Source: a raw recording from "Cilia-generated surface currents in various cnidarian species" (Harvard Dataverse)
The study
Live cnidarians of many groups (corals, anemones, octocorals, hydrozoans, jellyfish and others) were filmed after fluorescent beads were applied, to trace any water movement along the body surface and compare species. There are usually three specimens or colonies per species; no treatments or controls are recorded.

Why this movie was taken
It is one of three colony recordings of this lace coral, a branching calcified hydrozoan. A concentrated suspension of 63-75 µm beads was applied at an unrecorded time. Beads are bright dots, clumps or clouds, or discs when out of focus. Cilia are not labelled and no tissue stain is recorded; red and magenta tints depend on the lighting. It is a single magnified colour-camera view under red fluorescence lighting; the round black border is the edge of the optics. Orientation and µm per pixel are unknown, and glow enlarges the beads. Other objects may be substrate, dish or tools. Frames are 0.0667 s apart, 0 to 17.8 s (one frame in two kept, shrunk 4.5x, dark margins cropped). Beads can also sink, drift in leftover flow, move with the animal or stick in mucus; whole-view shifts and focus or brightness changes can come from the operator.

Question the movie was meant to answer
Do beads move along the surface of this colony, and if so where, in what direction and how consistently?

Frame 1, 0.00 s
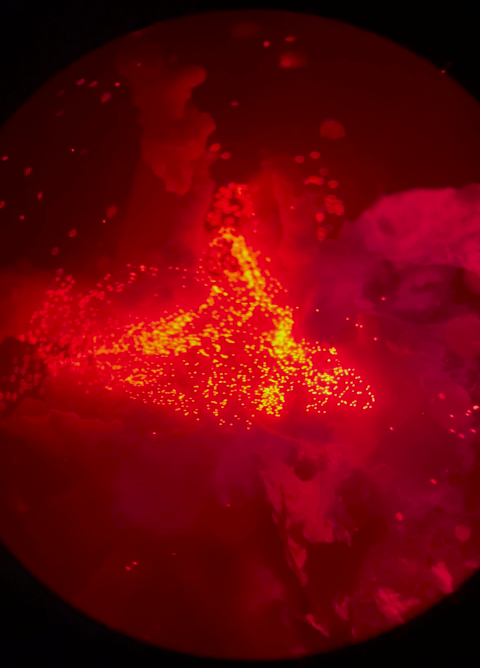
The system is a lace coral, a hydrozoan colony whose living tissue veneers and threads through a branching calcium carbonate skeleton. In stylasterids generally, feeding polyps (gastrozooids) sit in central pores ringed by slender defensive and prey-catching dactylozooids, and canals through the skeleton connect them and share food. The species lacks photosynthetic symbionts, so it depends on prey and particles brought by surrounding water. In many stony corals, epidermal cilia also drive water and mucus across the surface, bringing oxygen and clearing sediment. Whether this colony's tissue does so is the question, and bead travel is the readout.

At the start, the colony carries a heavy load of beads. They lie in dense bands and clumps that probably follow a branching part of the colony, with sparser single beads between them and a few isolated ones beyond. Blurred discs at the upper end of this mass show that the beads occupy several depths, some perhaps on out-of-focus branches or still suspended. The uneven load could reflect where beads settled, stuck in mucus or were gathered by flow; one frame cannot separate these. No polyps can be made out, so their state is unknown. Sustained travel along the tissue, independent of neighbouring skeleton, would support a surface current.

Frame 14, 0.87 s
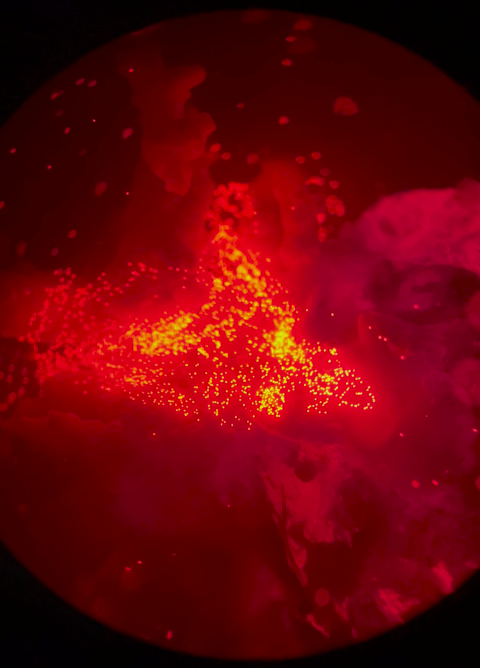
The colony is losing loose beads from its arms while the water around it moves. On the upper arm, the dense strand shifts across the arm, away from the junction side, and tipward at about two bead widths per second, opening into separate grains that blur as they enter a darker hollow below the tip. On the side arm, beads at the outer end slide away from the dense patch at a similar pace; those already at the edge travel faster and blur, so they are probably dropping to a deeper level. Loss toward two separate edges could be a loose pile spilling under gravity, or cilia clearing the tissue outward; handling flow could also have set it off. The outer lobe beyond the junction and the tight lower-edge cluster hardly move.

Sharp free beads beside the junction drift outward and slightly baseward by several bead widths, and blurred ones beyond the colony go tipward and sideways. The skeleton and substrate stay still, so camera shift cannot explain this. It is real water movement, but leftover flow from adding beads remains as plausible as ciliary pumping.

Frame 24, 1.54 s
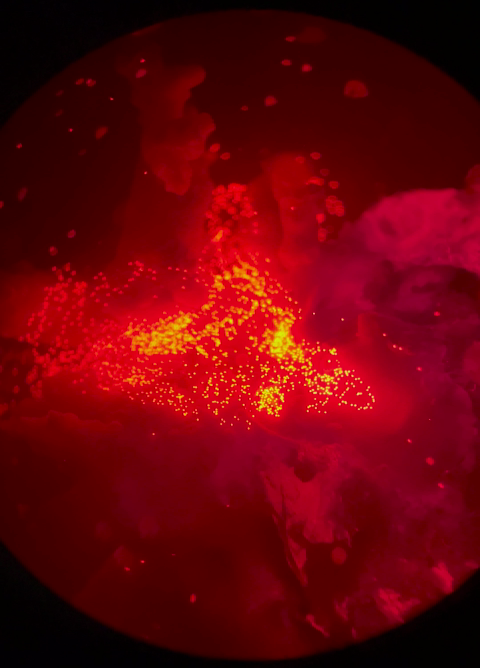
The upper arm's bead load keeps moving tipward and sideways into the hollow below the tip, at roughly half its earlier speed. The strand breaks away from a small remnant under the tip, and grains at the arm's base follow it tipward, so the movement is toward the tip and away from the junction. The blurred tip beads also begin to rearrange, closing the gap in their ring. On the side arm, beads at the outer end continue outward, at about half a bead width per second or more, leaving a growing dark gap at its edge. The junction and lower-edge patches hold. A pile running down toward two edges would do this; so would mucus being drawn along the tissue, and since the colony's orientation is unknown the two cannot be separated.

Free, blurred beads beyond the tip and beside the colony travel tipward many bead widths in 0.67 s. They share the tipward part of the strand's movement, but their sideways drift is opposite to it. That makes simple drag by this water an unlikely cause, though an eddy close to the tissue remains possible.

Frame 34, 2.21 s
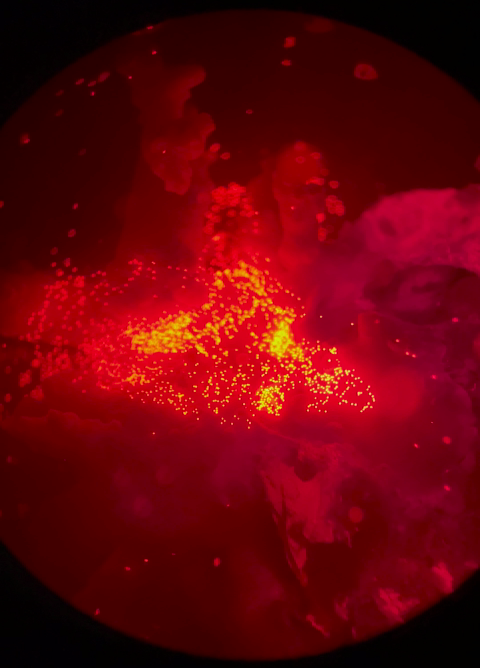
The colony's bead cover is slowing but has not stopped. Grains on the upper arm and its base still move tipward, at up to about half a bead width per second, and the hollow below the tip widens as more grains blur out at its edge. The tip cluster also reshapes, its ring closing into a denser cap. The side arm's outer end keeps sending beads outward, and the dark gap at its edge grows. A third, slower movement runs the other way: in the narrow strip between the outer lobe and the junction, beads creep together toward the junction patch at about a quarter of a bead width per second. Spilling of a loose pile explains the decline at the two edges; the gathering at the junction could be the same on a slope, or transport by mucus or cilia.

Beads on the neighbouring out-of-focus branch stay fixed, so they are probably attached. Blurred free beads beyond the tip, off the side and below the colony all travel tipward, many bead widths. Flow in a shared direction on both sides favours a bulk current over water pumped outward by the tissue.

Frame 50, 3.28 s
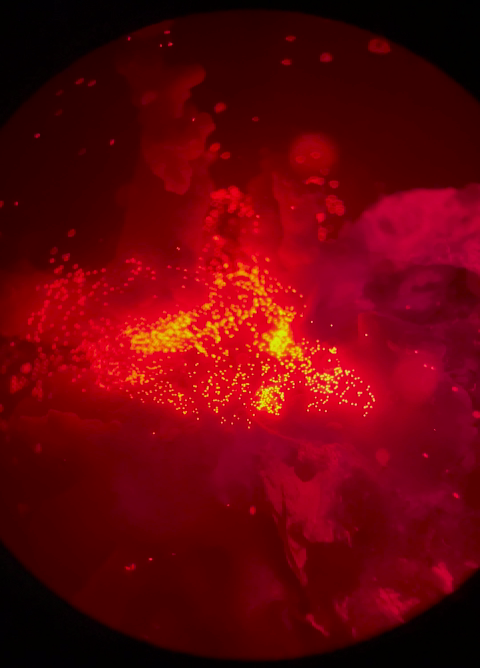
The bead layer is still being drawn from the upper arm into the hollow below the tip, more slowly. Grains at its margin move tipward and sideways at about a quarter of a bead width per second and fade out of focus, so the bare area widens by roughly a quarter. The blurred tip cluster opens in the middle as its beads part toward the tip and the flanks. The side arm's outer end goes on losing beads outward, and blurred clumps are now collecting beyond its edge, probably at a deeper level. Beads in the strip beside the outer lobe keep creeping toward the junction at an undiminished quarter of a bead width per second. Loss at edges fits spilling; a steady inward creep is less typical of a pile coming to rest, so mucus or cilia stay possible.

The surrounding water is clearly layered. Strongly blurred beads move tipward at near-constant speed, while smaller, sharper beads beyond the colony's side move less and often outward or the opposite way. Such depth-dependent flow probably reflects recirculation in the dish, so free-bead motion is weak evidence for pumping by the tissue.

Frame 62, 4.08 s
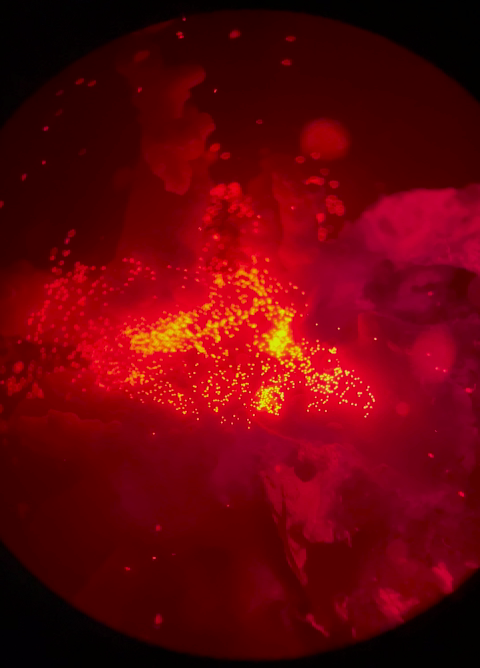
The colony's surface layer has slowed to a creep but is not at rest. The hollow below the tip is still widening as grains at its margin slip in, and the tip cluster is drawing into two clumps. The side arm's outer end moves outward at about a third of a bead width per second, and the strip beside the outer lobe still feeds the junction at a quarter. These motions go in different directions, and neither the outer end nor the strip follows the sideways drift of the visible water, so drag by that water is a poor explanation. Spilling, mucus shrinkage and cilia moving mucus remain open.

The most informative free beads are small, sharp ones beside the junction, probably near the colony's depth. They drift outward together, the nearest by two or three bead widths in 0.8 s and those farther out about twice as far. A passive surface slows nearby water by friction, giving this pattern; a cilia-driven stream would be expected to be fastest close to the tissue. Weak outward pumping remains possible. Blurred beads on both sides of the colony still head tipward at steady speed, so bulk flow has not decayed noticeably.

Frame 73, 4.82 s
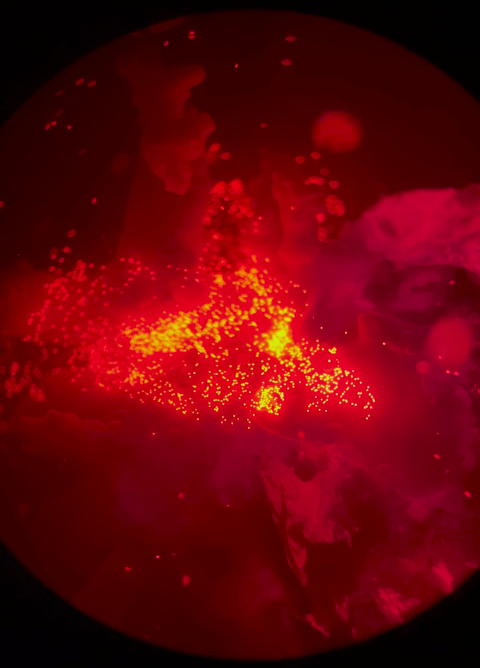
The colony's tissue still bears slow, local bead movement while the water flows past much faster. In the strip beside the outer lobe, nearly all beads creep toward the junction at about a quarter of a bead width per second, and at the side arm's outer end they creep outward at a similar rate. The two blurred clumps at the tip edge slightly tipward, whereas the outer lobe, the dense side patch and the lower-edge cluster scarcely move. Creep this slow is easily missed between neighbouring frames, but beads on the substrate do not share it. A spent pile should be stopping everywhere, so slow mucus or ciliary transport is a fair alternative; neither can be seen.

Sharp beads beside the junction continue away from the colony and slightly baseward, the nearest by about two bead widths and those farther out by three or four. This repeats the slow-near-tissue pattern expected from drag by a passive surface, although their depths are uncertain.

Moderately blurred beads below the colony and well beyond its far side travel tipward at similar speeds, while the largest blurred discs move more slowly. Such coherence across separated water points to bulk dish flow, probably sheared with depth.

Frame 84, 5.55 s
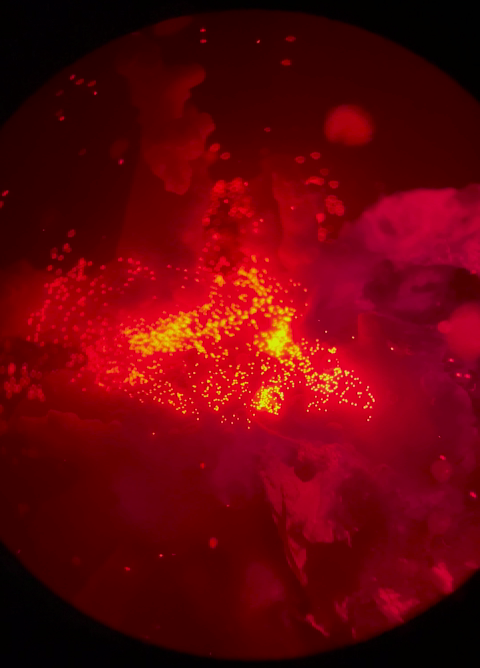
The colony's slow bead transport goes on unchanged in two places. Beads in the strip beside the outer lobe keep creeping toward the junction, and those at the side arm's outer end keep moving outward, each by about a fifth of a bead width in 0.7 s, while the substrate shows none of this. The hollow below the tip stays about the same size, with a few blurred grains inside it and others edging toward it, so little is spilling now. The near-constant creep in the strip is better explained by something still pulling, such as contracting or cilia-moved mucus, than by a single slump, though slow settling on a slope cannot be excluded.

The water remains layered. Blurred beads below the colony, beyond its far side and past the tip all travel tipward and slightly sideways by about the same distance, while a few beads below the colony stay fixed, probably on substrate. Such matched speeds across water that far apart point to dish flow.

The sharp beads beside the junction still move outward and slightly baseward. The nearest covers about two bead widths, roughly two-thirds as far as the farther ones, so the slow-near-tissue gradient persists.

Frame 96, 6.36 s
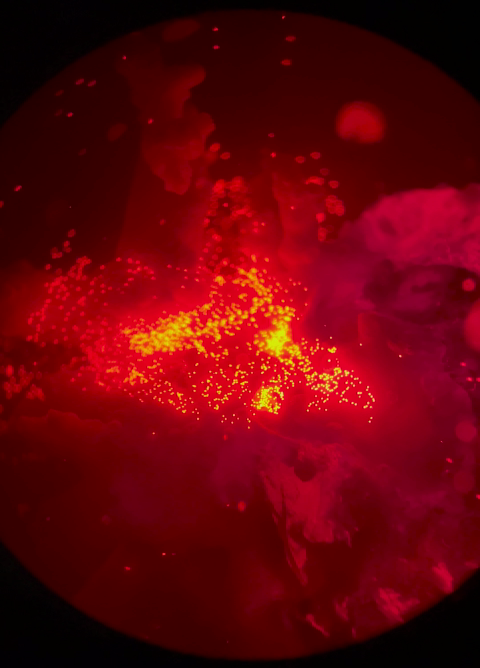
The colony's tissue still bears a slow, directed creep of beads. The strip beside the outer lobe feeds the junction patch at about a quarter of a bead width per second, and the side arm's outer end moves outward equally slowly. Grains at the upper arm's base also inch tipward. The outer lobe and lower-edge cluster stay almost still, so whatever acts does so locally and not over the whole surface.

Beside the junction, sharp free beads again move outward and slightly baseward by two to four bead widths, the nearest still slower than the farther ones. That fits drag from a passive surface, or slow water at the depth of the tissue. It runs nearly opposite to the strip's creep toward the junction, so this water is not dragging those beads along.

Free beads over wider areas keep moving steadily tipward and sideways, covering nearly equal distances below the colony, beyond its far side and beside it. A sharper bead slips past the tip along a similar course, a little more slowly. Water close to the tip, if that bead's depth matches, thus seems to share the dish flow, which probably passes over the colony rather than originating from its tissue.

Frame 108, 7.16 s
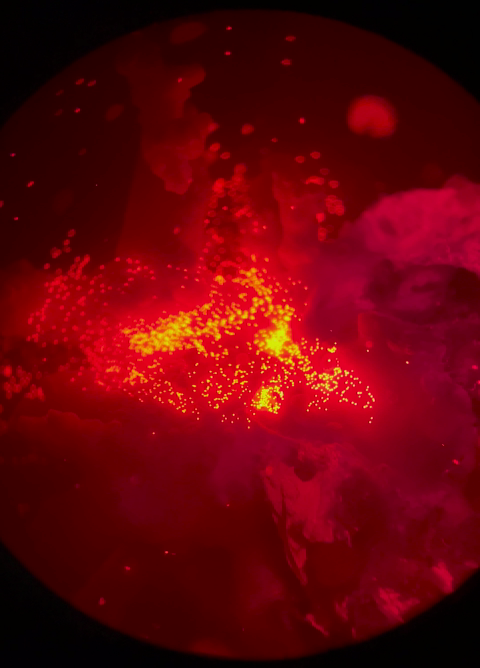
The colony's junction patch keeps gaining beads slowly. Grains in the strip beside the outer lobe creep toward it by about a fifth of a bead width in 0.8 s, and the patch has become denser and brighter. At the side arm's outer end the creep is outward at the same rate, and along the hollow below the tip a short chain of blurred grains lies across its lower margin, where beads are still edging in. The water nearby does not move these ways, so it is probably not the carrier. Mucus drawing together, weak ciliary transport or slow settling could be.

A sharp bead beyond the tip travels tipward and sideways almost as far as a blurred bead below the colony, and one crossing near the neighbouring branch moves similarly, so water near the tip is not consistently slower. A large blurred bead also emerges over the tip and moves off tipward without disturbing the beads under it, so it is probably at another depth.

One faint bead near the sharp one creeps slightly baseward, and sharp beads beside the junction drift outward and baseward by two or three bead widths. Such opposing paths fit depth-layered dish flow, perhaps with slow sinking.

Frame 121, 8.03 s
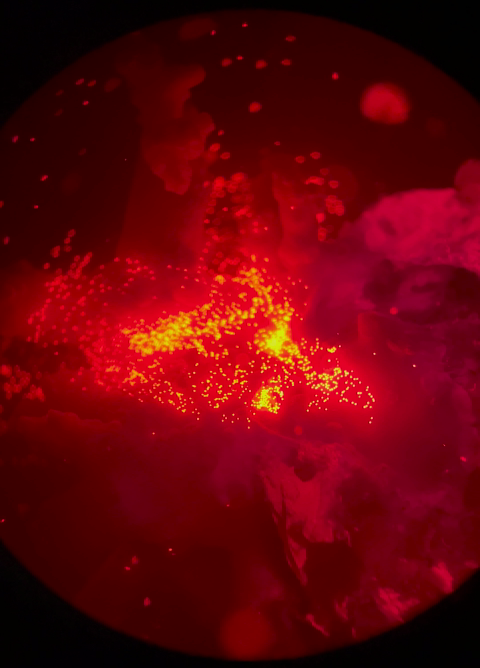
The colony's strip beside the outer lobe still delivers beads toward the junction, at about a quarter of a bead width per second and no slower than several seconds ago. The side arm's outer end keeps creeping outward. The tip, outer lobe and lower-edge cluster change little. A loose pile would normally slow as it settles, so this steadiness mildly favours a continuing pull by mucus or cilia; unlabelled, they cannot be told apart here.

Beside the junction, two layers of water separate clearly. A moderately blurred bead heads tipward and outward, many bead widths in 0.87 s, while a sharp bead close by in the view drifts only a few bead widths outward and baseward. Their different focus and near-opposite paths support depth-layered flow.

That faster tipward course is shared by beads below the colony and a sharp one beyond the tip. Blurred beads also come off past the upper-arm tip one after another, steeply tipward and faster than the rest of the stream. The beads of the tip cluster below them stay in place, so these were probably carried over the tip from farther down the view, although release from the colony is possible. Bulk dish flow remains the simplest driver.

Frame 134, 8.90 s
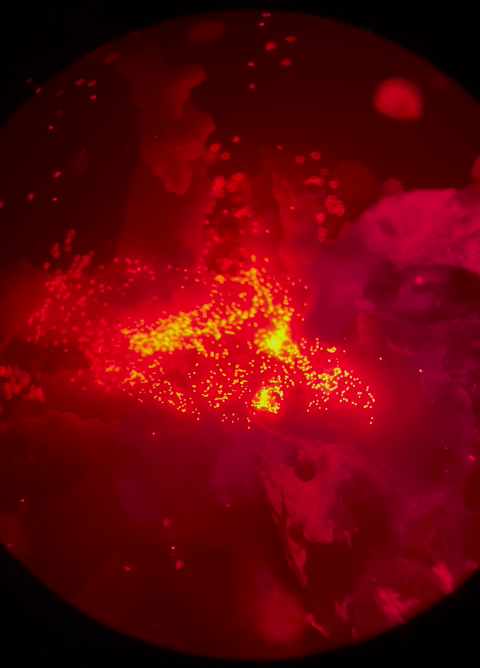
The colony's slow local transport continues. Beads in the strip beside the outer lobe creep toward the junction and those at the side arm's outer end creep outward, each by only about a fifth of a bead width in 0.87 s, and grains above the arm's base inch toward the hollow below the tip. Elsewhere the layer is nearly still, held perhaps by mucus. The separate directions argue against one current sweeping the whole surface.

The free water keeps its course. Two beads below the colony and the moderately blurred one beside the junction travel tipward and outward at steady speed over similar distances, while sharp beads below the colony stay fixed. Beside the junction, the sharp beads drift outward and slightly baseward, the nearer by about two bead widths and the farther ones by about three, so slow water still lies next to the tissue.

Another bead passes between the tip and the neighbouring bare branch and heads tipward, following the earlier ones, while the tip cluster below stays put. This repeated route favours beads carried past in a shared stream over wholesale shedding, though occasional release remains possible. Continued bulk dish flow explains this best.

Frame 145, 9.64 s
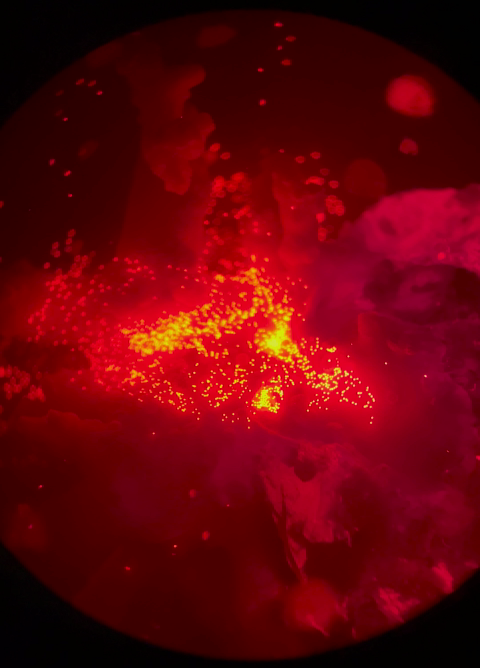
The colony's strip beside the outer lobe goes on feeding the junction patch, by about a sixth of a bead width in 0.74 s, and the side arm's outer end goes on creeping outward. A few blurred grains lie in the hollow below the tip and shift slightly, while those along its margin edge toward it, so that area is not wholly inactive. The tip, outer lobe and lower-edge cluster hold. Slow mucus or ciliary transport, or settling down a slope, would each account for creep confined to these places.

Beside the junction, the sharp beads drift outward and baseward by two bead widths or so, and the nearer two are slowing, as sinking beads would on nearing the substrate. Pumping by the tissue is therefore a weaker reading of their drift.

Free beads below the colony and past the neighbouring out-of-focus branch travel tipward and outward at nearly constant speed over similar distances. A blurred bead beyond the colony's side climbs more steeply at comparable speed, yet very large blurred discs nearby creep mostly sideways. Such steady flow, differing with apparent depth, fits sheared dish circulation probably bending around the branches.

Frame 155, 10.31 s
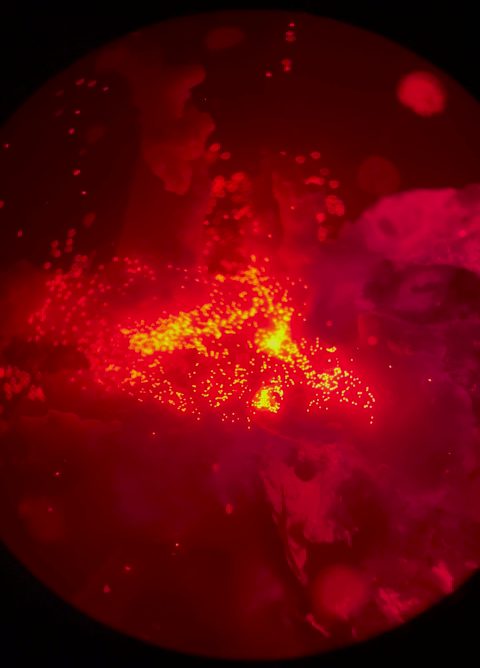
The colony's bead creep persists at the same slow rate. Every tracked grain in the strip beside the outer lobe moves toward the junction, by about a sixth of a bead width in 0.67 s, and the side arm's outer end still moves outward. The hollow below the tip stays open and nearly constant in size. Beads on the tip, outer lobe and lower-edge cluster hold. Such agreement among neighbours suggests they share one bed, probably mucus, being drawn along; what draws it is not visible.

The clearest evidence for layered water comes from two pairs beyond the tip and the colony's side. A bead heading tipward and outward at steady speed passes a neighbour that creeps slightly outward and baseward. Nearby, the steeply climbing blurred bead appears to run into the large blurred disc, yet neither visibly changes course, so they are probably crossing at different depths.

Beads below the colony and one over the adjacent substrate travel tipward and outward by broadly similar distances. The two sharp beads beside the junction repeat their outward, baseward drift more slowly. Steady opposing flows fit sheared dish circulation better than pumping by the tissue.

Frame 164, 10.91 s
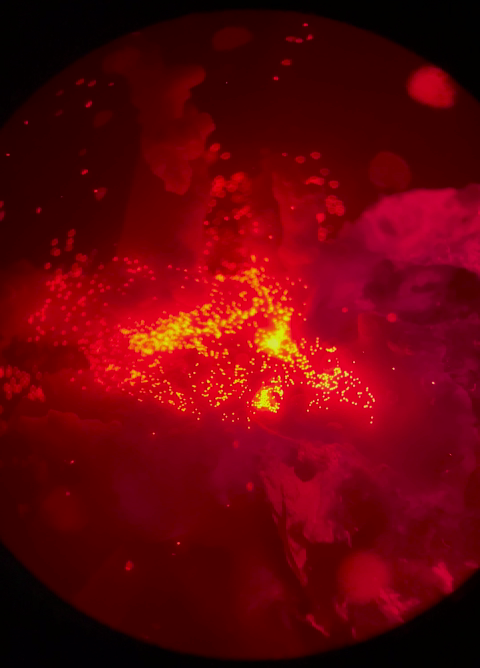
This colony's slow surface movement continues in the same places: beads in the strip beside the outer lobe creep toward the junction, and those at the side arm's outer end creep outward, each by about an eighth of a bead width in 0.6 s. The tip, outer lobe and lower-edge cluster show almost none. The movement is coherent but so slight that mucus tightening around its beads would suffice.

The case for an external current in the free water strengthens. Beads below the colony, beside the junction and on the opposite side of the colony all follow nearly parallel tipward, sideways paths over almost equal distances. Their shared sideways motion heads toward the colony on one side and away from it on the other, so water is crossing the site; outward pumping would be expected to send it away on both.

One bead below the colony runs into line with a stationary one, which stays put, so they probably lie at different depths. Two faint discs beyond the colony's side move less than half as far, but an equally blurred disc over the substrate nearly keeps pace with the stream, so blur alone does not identify a slow layer. The sharp beads beside the junction continue their slowing outward, baseward drift.

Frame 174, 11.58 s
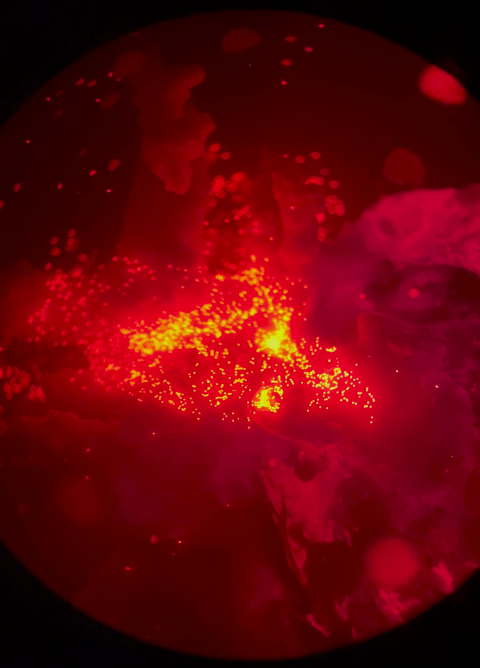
The colony's remaining upper-arm strand is beginning to part. Its grains beside the hollow draw tipward and together, while those nearer the junction stay with the lower tract, so the neck between them thins. The strip beside the outer lobe still creeps toward the junction and the side arm's outer end still creeps outward, at about a sixth of a bead width per second. Tension in a shared mucus layer would pull a strand apart in this way; sliding of separate grains down opposite slopes could look the same.

Below the colony, the bead that had run into line with a stationary one has now come out the other side, still heading tipward and outward at full speed, and the stationary one has not moved. That supports the reading that they lie at different depths and never touched.

Beside the junction, the water looks graded rather than split into two layers. A blurred bead keeps pace with the stream below the colony, a fainter one nearer the tissue covers about two-thirds of that distance in a similar direction, and the sharp beads drift outward and baseward by about a bead width, the nearest least. Dish flow sheared with depth would do this; friction near the colony may contribute, but the depths are unknown.

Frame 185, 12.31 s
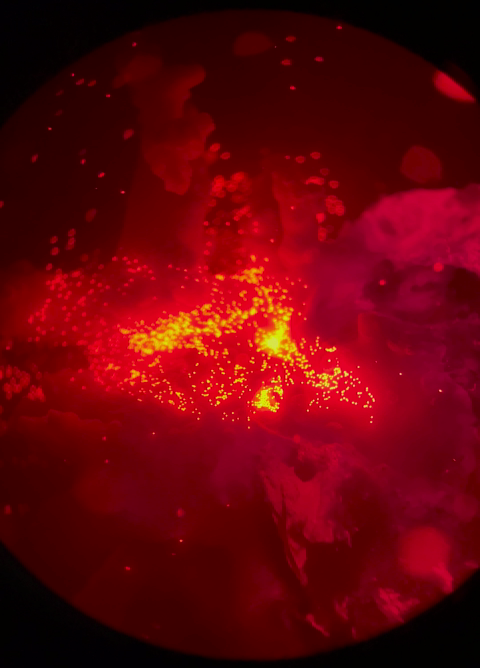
This colony's upper-arm strand has now come apart. Its upper part gathers into a separate clump at the edge of the hollow below the tip, and its lower part stays joined to the junction tract, leaving a gap between them. Local gathering into clumps fits mucus drawing its beads together; a ciliary stream in one direction would carry both parts alike. The strip beside the outer lobe meanwhile keeps creeping toward the junction and the side arm's outer end outward, both very slowly, while the tip, outer lobe and lower-edge cluster hold.

The graded flow beside the junction persists: the blurred bead there keeps pace with the stream below the colony, and the fainter one again covers about two-thirds of its distance. A similar spread shows below the colony, where two small beads head tipward and outward at roughly half to two-thirds the speed of a blurred neighbour. Slower water is therefore not special to the junction, which favours dish-wide shear over a local effect of the tissue.

Direction varies too. A very large disc over the substrate travels nearly as fast as the stream but mainly sideways, so the current probably turns with depth. The sharp beads beside the junction are drifting ever more slowly.

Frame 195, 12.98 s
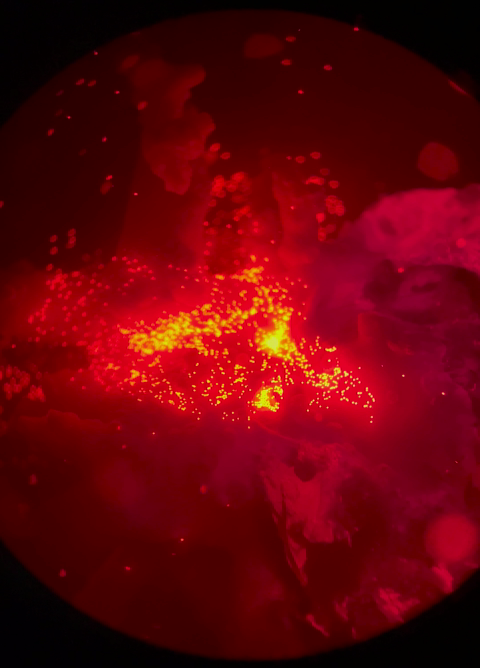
The colony's new clump beside the hollow below the tip rounds up slightly as its grains draw together, and the gap separating it from the lower tract stays open. The strip beside the outer lobe creeps on toward the junction, and the side arm's outer end creeps outward, each by about a tenth of a bead width in 0.67 s; the substrate shows no such movement. Mucus drawing in remains the simplest single explanation, with weak ciliary transport or settling still possible.

A blurred bead just off the lower edge heads toward the colony at steady speed, matching the tipward, sideways stream below it. It neither slows nor turns as it nears the fixed beads, so it is probably at another depth and shows no sign of water being pumped outward there.

The slow outward, baseward drift beside the junction continues, but a sharp bead farther away over the substrate drifts the same way, so it extends beyond the tissue. This modestly favours a slow dish layer or sinking over local pumping. The very large disc over the substrate again moves more sideways than the stream, at nearly its speed, supporting a current that turns with depth.

